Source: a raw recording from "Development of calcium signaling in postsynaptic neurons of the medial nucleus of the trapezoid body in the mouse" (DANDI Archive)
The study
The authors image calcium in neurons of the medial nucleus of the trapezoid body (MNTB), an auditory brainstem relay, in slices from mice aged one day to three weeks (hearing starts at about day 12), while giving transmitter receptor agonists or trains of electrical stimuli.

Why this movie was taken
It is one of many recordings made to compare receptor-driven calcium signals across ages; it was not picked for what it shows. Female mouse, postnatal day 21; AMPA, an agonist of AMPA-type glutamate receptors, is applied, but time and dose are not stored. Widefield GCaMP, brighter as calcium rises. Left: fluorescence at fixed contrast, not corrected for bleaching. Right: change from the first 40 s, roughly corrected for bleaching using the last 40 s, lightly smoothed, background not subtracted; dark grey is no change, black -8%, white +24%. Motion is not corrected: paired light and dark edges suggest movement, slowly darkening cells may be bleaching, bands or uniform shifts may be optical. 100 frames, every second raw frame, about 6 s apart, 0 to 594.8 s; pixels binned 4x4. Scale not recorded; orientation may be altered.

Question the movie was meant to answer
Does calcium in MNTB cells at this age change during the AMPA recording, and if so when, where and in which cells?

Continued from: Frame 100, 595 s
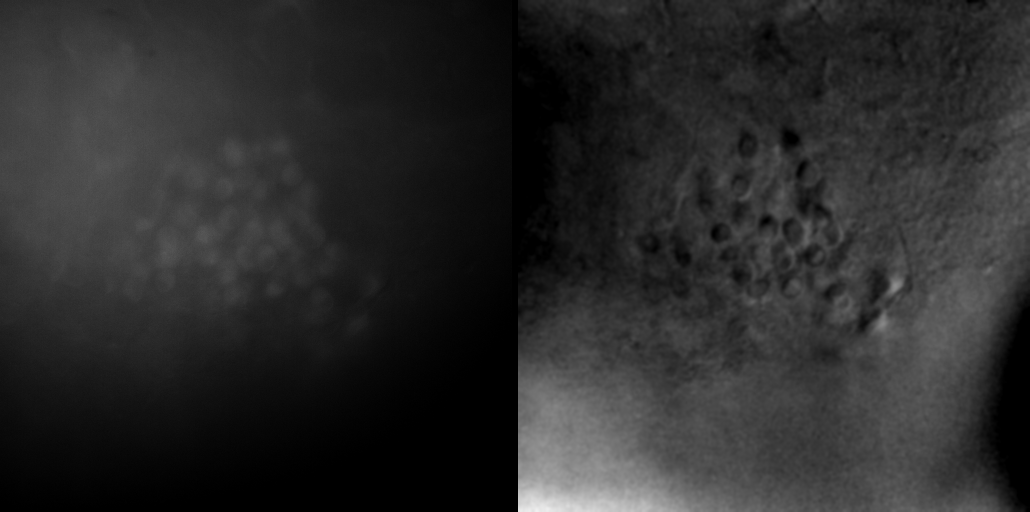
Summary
MNTB principal neurons normally receive fast glutamatergic drive from calyces of Held and send out glycinergic inhibition. Bath AMPA bypasses the calyx: calcium could enter through the receptors or through voltage-gated channels, while potassium channels, buffers and pumps limit the rise.

At 0 s the clustered somata had uneven resting GCaMP brightness. From about 54 s, edges around the cells indicated slight tissue movement. From about 150 s the tissue beside the cluster brightened by about 5%, with cell-like bodies, streaks and a looped structure standing out; the diffuse part faded by 228 s, while the bodies and loop stayed raised for minutes. One or two central somata rose briefly at 156-174 s and another jumped at 186 s. One soma may have risen slowly around 324 s. From 366 s two somata brightened, from about 427 s at least four more, and at 487-511 s at least three; each rose over roughly 20-40 s by 2-4% relative to nearby tissue, and most declined slowly. The whole field also dimmed in single steps at 234, 360 and 469 s, too synchronously for calcium clearance, with the light redistributed by 493 s. By 595 s raw fluorescence had fallen greatly, probably mostly through bleaching, and many somata were darker than the tissue between them.

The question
Yes, calcium changes, in two phases. The first, from about 150 s, lies mainly outside the principal cluster, in unidentified process-bearing cells and neuropil, with only a few somata joining. The second, mostly from 366 to about 510 s, consists of slow, staggered rises in roughly ten of about 45 resolved principal neurons. Much of it was hidden in the change map, where most of the cluster lay below the floor, but each cell stands out against its neighbours in the raw fluorescence. The signals are cell-shaped, lack paired edges and do not follow the drift. Most somata show no clear response, though small ones could be missed. Drug time and dose are not stored. AMPA is still the likely trigger: AMPA recordings at P8 and P14 from other mice also begin near 150 s, and another P21 AMPA slice shows staggered somatic rises. No drug-free control was seen.

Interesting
First, process-bearing cells beside the cluster responded minutes before most principal neurons. Glia or other neurons may admit calcium more readily than mature MNTB somata. Confidence is high for the order, low for cell identity. Use timed AMPA, an AMPA-receptor blocker, confocal imaging and cell-type markers.

Second, principal neurons were recruited singly over minutes instead of together. Each may hold off calcium entry with low-threshold potassium current until depolarization or slowed clearance tips it over; slow drug penetration or failing health are alternatives. Confidence is high for the pattern, low for its cause. Block low-threshold potassium or calcium channels during timed AMPA, and test whether silent and active cells differ in depth.

Third, by 595 s many somata were darker than their surroundings, several as dark rings with paler centres. Cytoplasmic indicator may bleach faster than the diffuse background; defocus or displacement could contribute. Confidence is high for the pattern, low for its cause. A calcium-insensitive reference fluorophore and drug-free recordings would help.

